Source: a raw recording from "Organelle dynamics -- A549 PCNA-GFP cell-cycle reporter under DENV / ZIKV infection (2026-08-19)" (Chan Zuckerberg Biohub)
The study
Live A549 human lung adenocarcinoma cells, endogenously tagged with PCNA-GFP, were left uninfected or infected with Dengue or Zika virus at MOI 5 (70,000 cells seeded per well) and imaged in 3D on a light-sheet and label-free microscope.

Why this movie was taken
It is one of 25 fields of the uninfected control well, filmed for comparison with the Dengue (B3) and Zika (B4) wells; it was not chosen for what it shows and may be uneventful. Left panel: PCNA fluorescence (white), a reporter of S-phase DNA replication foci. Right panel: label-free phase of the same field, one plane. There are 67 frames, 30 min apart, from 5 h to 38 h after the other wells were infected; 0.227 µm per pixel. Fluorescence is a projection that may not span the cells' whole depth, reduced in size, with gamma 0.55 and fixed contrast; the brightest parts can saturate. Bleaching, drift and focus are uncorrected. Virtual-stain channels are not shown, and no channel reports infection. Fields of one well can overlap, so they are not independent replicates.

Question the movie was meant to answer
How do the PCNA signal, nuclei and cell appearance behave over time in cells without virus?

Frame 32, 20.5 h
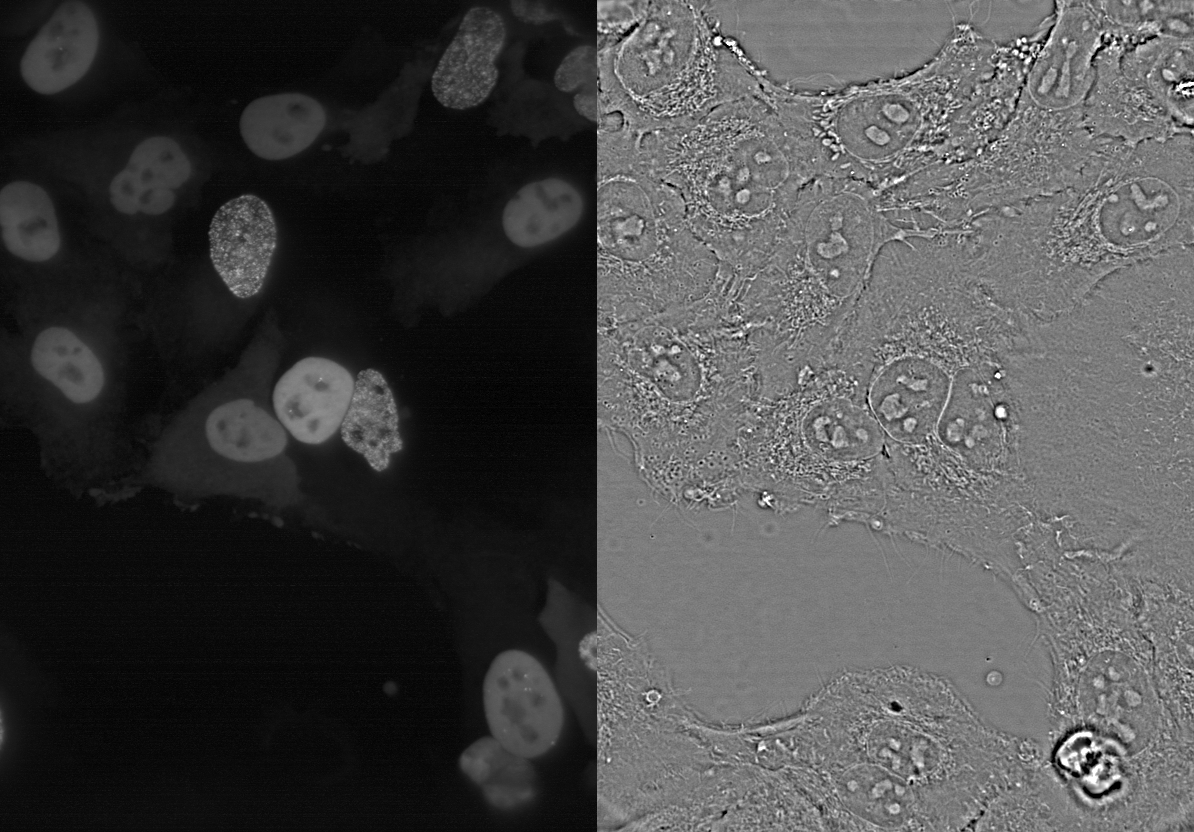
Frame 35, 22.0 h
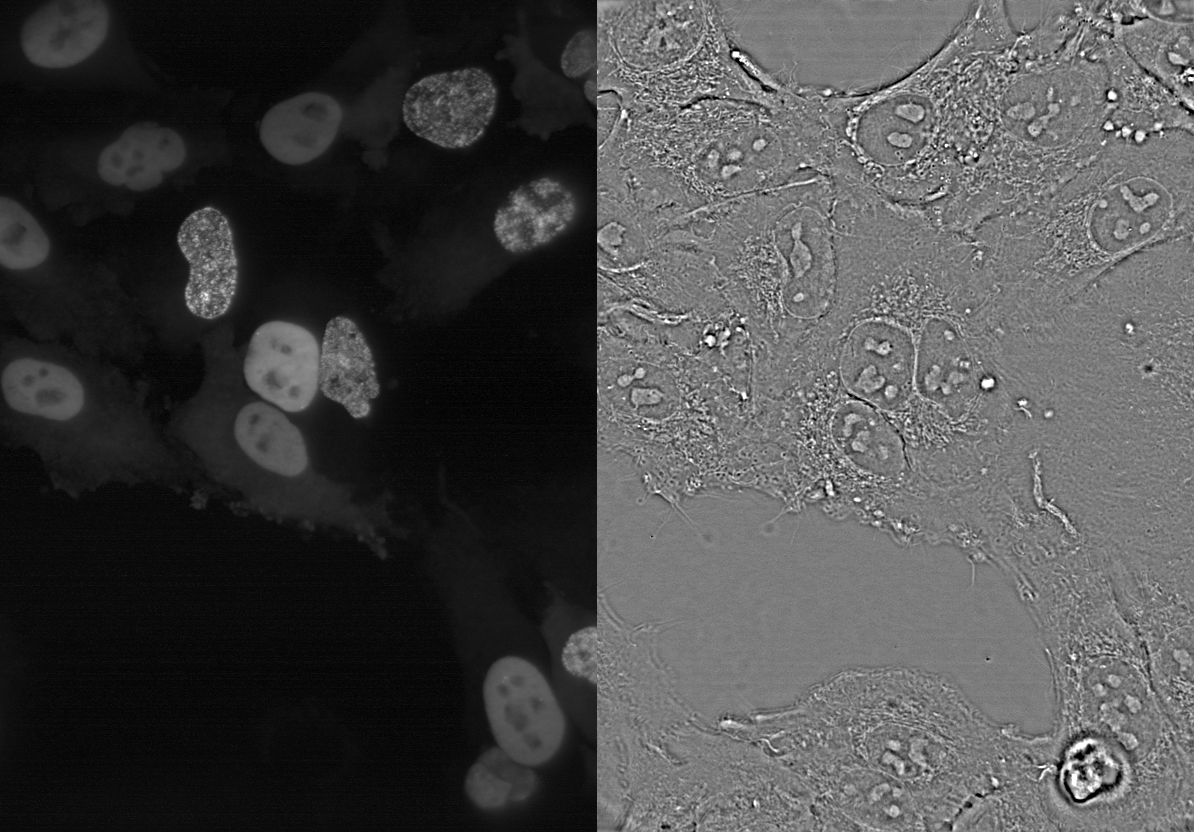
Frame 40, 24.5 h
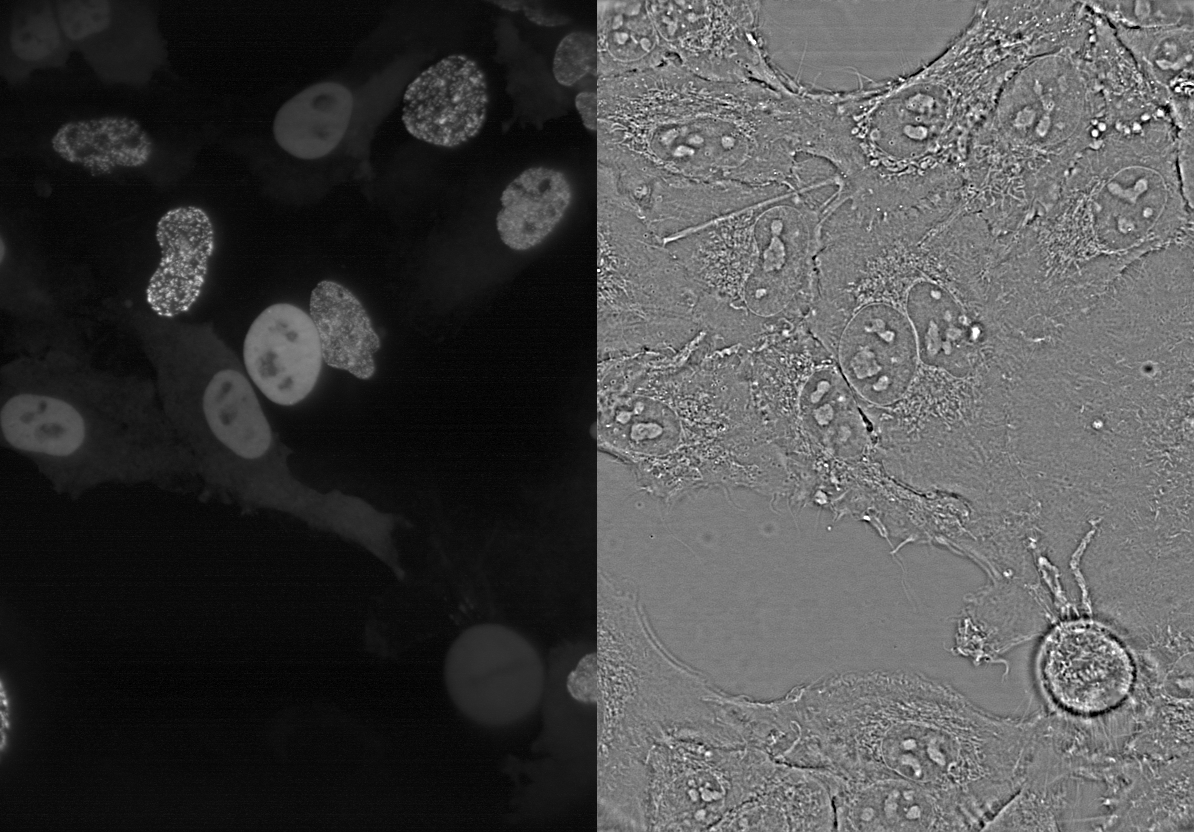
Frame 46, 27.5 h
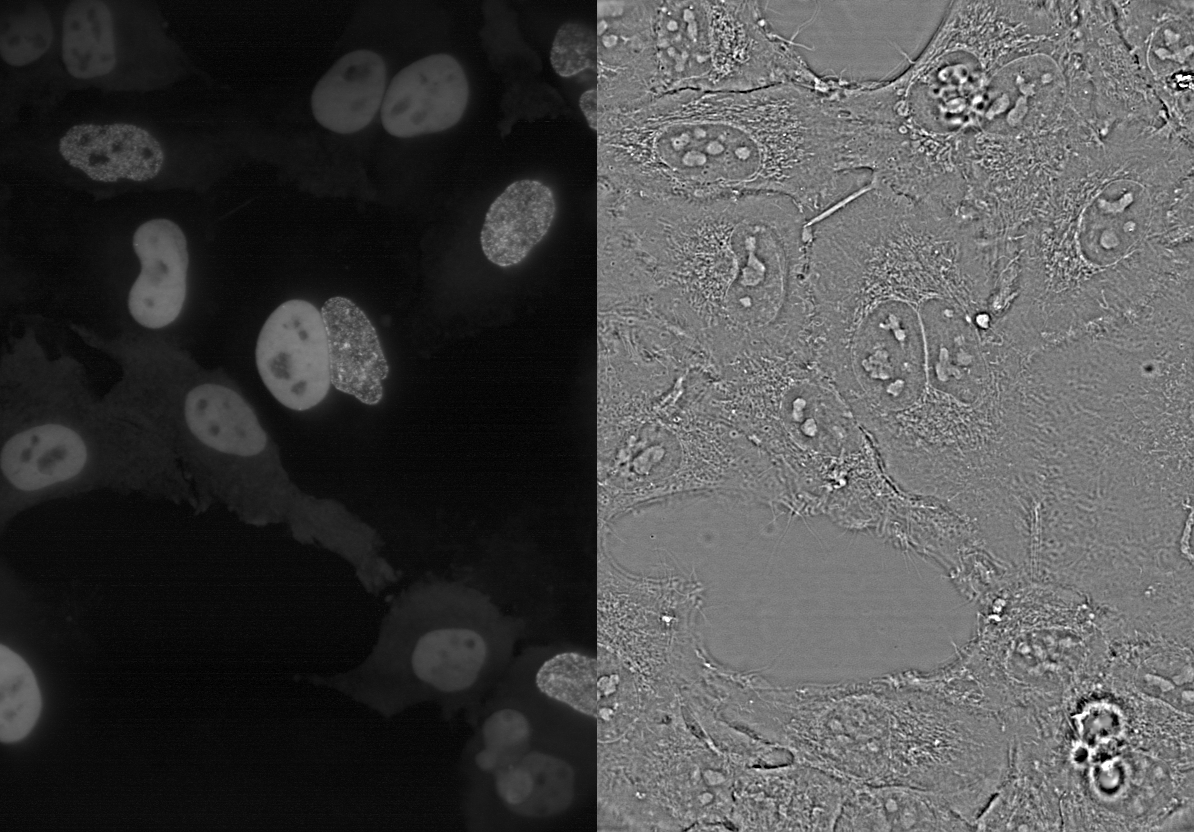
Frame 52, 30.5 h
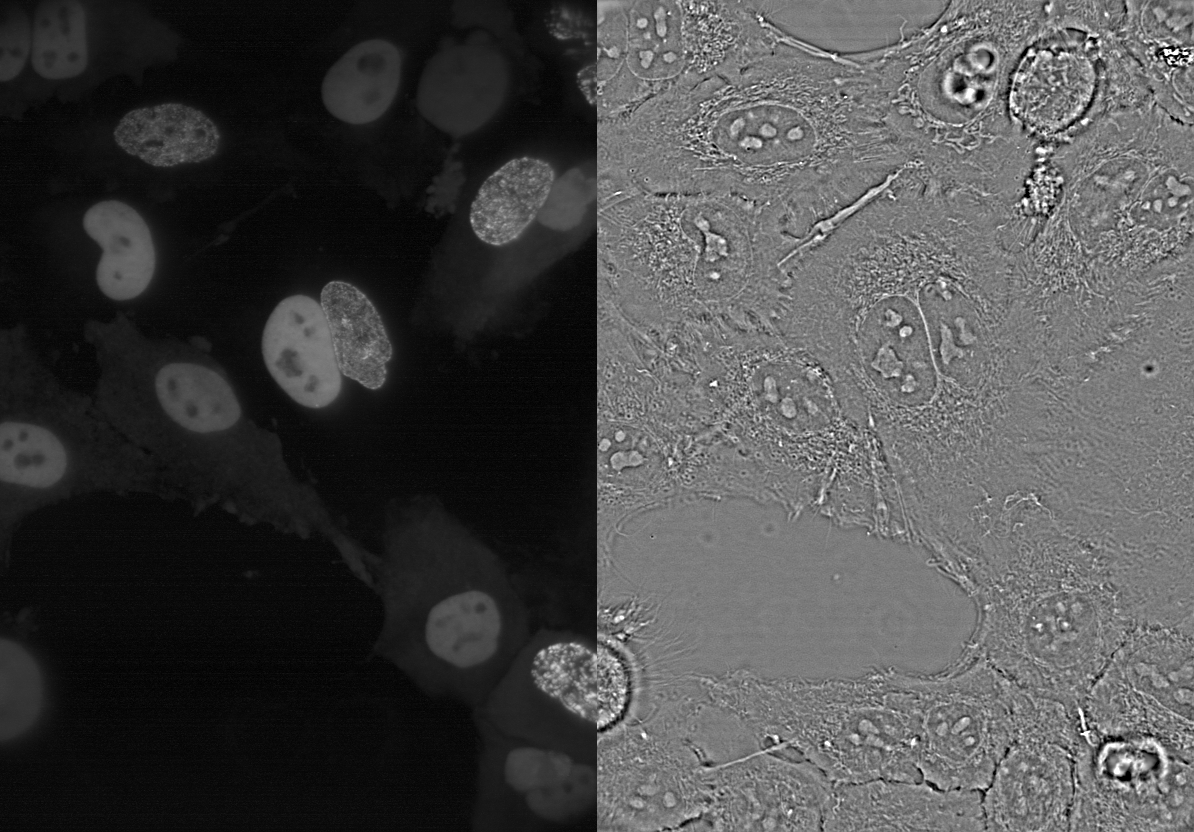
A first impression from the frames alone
A nucleus that completed S phase stays smooth and grows for 18 h without mitosis. Frames: its foci coarsen and vanish by about 20 h, a few pinpoint foci linger to about 22 h, and the nucleus then stays smooth with clear nucleoli to the end while its area rises from about 270 to 365 µm². Other post-S cells here round within about 1.5-5.5 h. Known: cells can enter durable G2 arrest or leave the cycle from G2 through p53 and p21, and A549 cells have wild-type p53. Inference: independently of any fusion, residual damage could have triggered G2 exit in this untreated cell. That would be a background rate to subtract before assigning G2 delay to a virus. Flattening could explain part of the area increase.

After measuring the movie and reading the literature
Fused cell's finished nucleus waits 18 hours undivided
In one cell of an uninfected lung-cancer culture, a nucleus that had finished copying its DNA did not divide for at least 18 hours while it shared a cell body, apparently after cell fusion, with a nucleus still copying its DNA; whether the sharing caused the wait is untested, and six unfused control cells also went 10 to 31 hours without dividing.

First, what is not shown. That the neighbouring nucleus causes the delay was not and cannot be tested here: there is one cell, no perturbation, no membrane, p21 or cyclin marker, and the movie ends before the partner nucleus finishes.

What is seen. One nucleus loses its late replication foci around frame 30 and does not divide in any of the next 37 frames, at least 18 h. Its projected area rises about 43% with a flat summed PCNA signal, so flattening is as good an account as growth. Of 34 control nuclei followed from S end to mitosis, all took 2-7 h, including 5 of 5 in this field; one further nucleus left the frame undivided at about 9 h.

The reader set fusion aside, yet it is the striking feature. A newborn cell crawls onto the replicating host. Within one or two frames its cytoplasmic PCNA falls to about half and the host's rises. Entering S phase can itself dim cytoplasm, so I measured 38 S entries in the five control movies: none fell as far (0.71-1.13 against about 0.54). The host's rise is clear above and to the left but absent on the right. Thereafter two nuclei share one organelle ring. Fusion is therefore very likely, but inferred.

The partner replicates throughout the wait. Since replication is known to restrain mitotic kinases within a cell (PMC6039720), a shared cytoplasm would explain the delay; I put this at 0.55. A multinucleate cell in field 0098 entered mitosis only after its last nucleus finished, all nuclei together. That agrees, but its 4-5 h wait is ordinary, so it is not proof. PEG-fused CHO cells can enter mitosis beside S nuclei (PMC6721583), so any restraint is not absolute.

The strongest contrary result is the reader's own idea. Six of 40 classified unfused nuclei, five in field 0004 and one in 0077, also stayed smooth for 10.5-31 h; one was checked for borders against its S-phase neighbours. Long G2 or G2 exit therefore exists without virus or fusion. p21-linked arrest is plausible (PMC5364389) but untested. The clustering means six of 40 is not a rate for the well. Whether lingering foci predict delay is inconclusive.

New here is one live example in uninfected A549 of a known kind of behaviour. Practical message: score multinucleate or fused cells separately, and measure the background in several control fields, before ascribing G2 delay to a virus.

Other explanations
1. Fusion-independent G2 delay or exit, e.g. p53/p21, about 0.33. For: 6 of 40 classified unfused control nuclei (34 divided) stayed smooth 10.5-31 h; five of the six are in one field, so this is not a well rate. One was checked beside S-phase neighbours and has visible cell borders; one of the six has a bilobed nucleus. Against: 0 of 5 in this field. Untested: p21, cyclin B1, γH2AX.
2. Fusion- or tetraploidy-triggered arrest rather than waiting, about 0.09. Predicts no mitosis after the partner finishes; untestable by 38 h.
3. Two overlapping unfused cells, about 0.03. Against: cytoplasm change in both cells, S-entry control, shared ring for about 20 h.
Projection or display artefact: a projection could make two stacked cells look joined and could turn flattening into apparent growth; it cannot hide a mitosis in 37 consecutive frames. Fixed contrast and gamma were undone for intensity means (cytoplasm patches are raw grey levels); smooth frames are unsaturated. The 30 min interval does not blur an 18 h wait.

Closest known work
Nearest opened: PMC6039720: ongoing DNA replication restrains CDK1/PLK1 and sets mitotic timing, read with PCNA foci. Same logic; done within single-nucleus cells, with perturbation.
PMC6721583 (opened): PEG-fused CHO cells with nuclei in different phases; some mitoses begin with S nuclei present. Same kind of cell; induced fusion, fixed spreads; partly contrary.
PMC5364389 (opened): endogenous S-phase damage raises p21 in mother G2; aphidicolin causes p53/p21-dependent G2 arrest in RPE1. Supports rival 1.
PMC5418196 (opened): cell-cycle exit from G2 after etoposide.
PMC5464964 (opened): endogenous PCNA as cell-cycle reporter; no fusion in passages read.
PMC5541689, PMC8470238 (search result only): spontaneous cancer-cell fusion.
Rao and Johnson 1970 S/G2 fusions: from memory, not opened.
Left as new: one spontaneous, live-recorded example with endogenous PCNA in uninfected A549. The principle is not new.

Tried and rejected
Do lingering pinpoint foci predict delay? Counts 1.5 h after S end: long-delay nuclei 18-38, dividing nuclei 1-38 (p=0.03, uncorrected); the detector also counts texture and the host mask merges with its neighbour. Inconclusive; dividing nuclei carry late foci too.
S-entry import as sole cause of the donor's dimming: tested, 0 of 38 as strong.
Early host-ring measurement was contaminated by the left neighbour and was replaced. The donor patch at frame 25 includes the passing nucleus and was ignored.
Tracks other4/11, other4/20, other5/0, other5/1 and main/31 looked long but contained a mitosis.
Left out of the 34: other2/26 (left frame), other4/2 (left frame undivided at about 9 h; counts against a strict 7 h limit), other4/8 and other5/11 (edge), other3/36 (ambiguous), other3/6 (the multinucleate cell of), and nuclei whose S end came too late to classify. The tracker missed the host itself, so the census is not exhaustive.
Second asynchronous pair: 14 candidate lasting pairs reviewed, 3 of them the main pair or its neighbour; no second long-waiting fused pair.

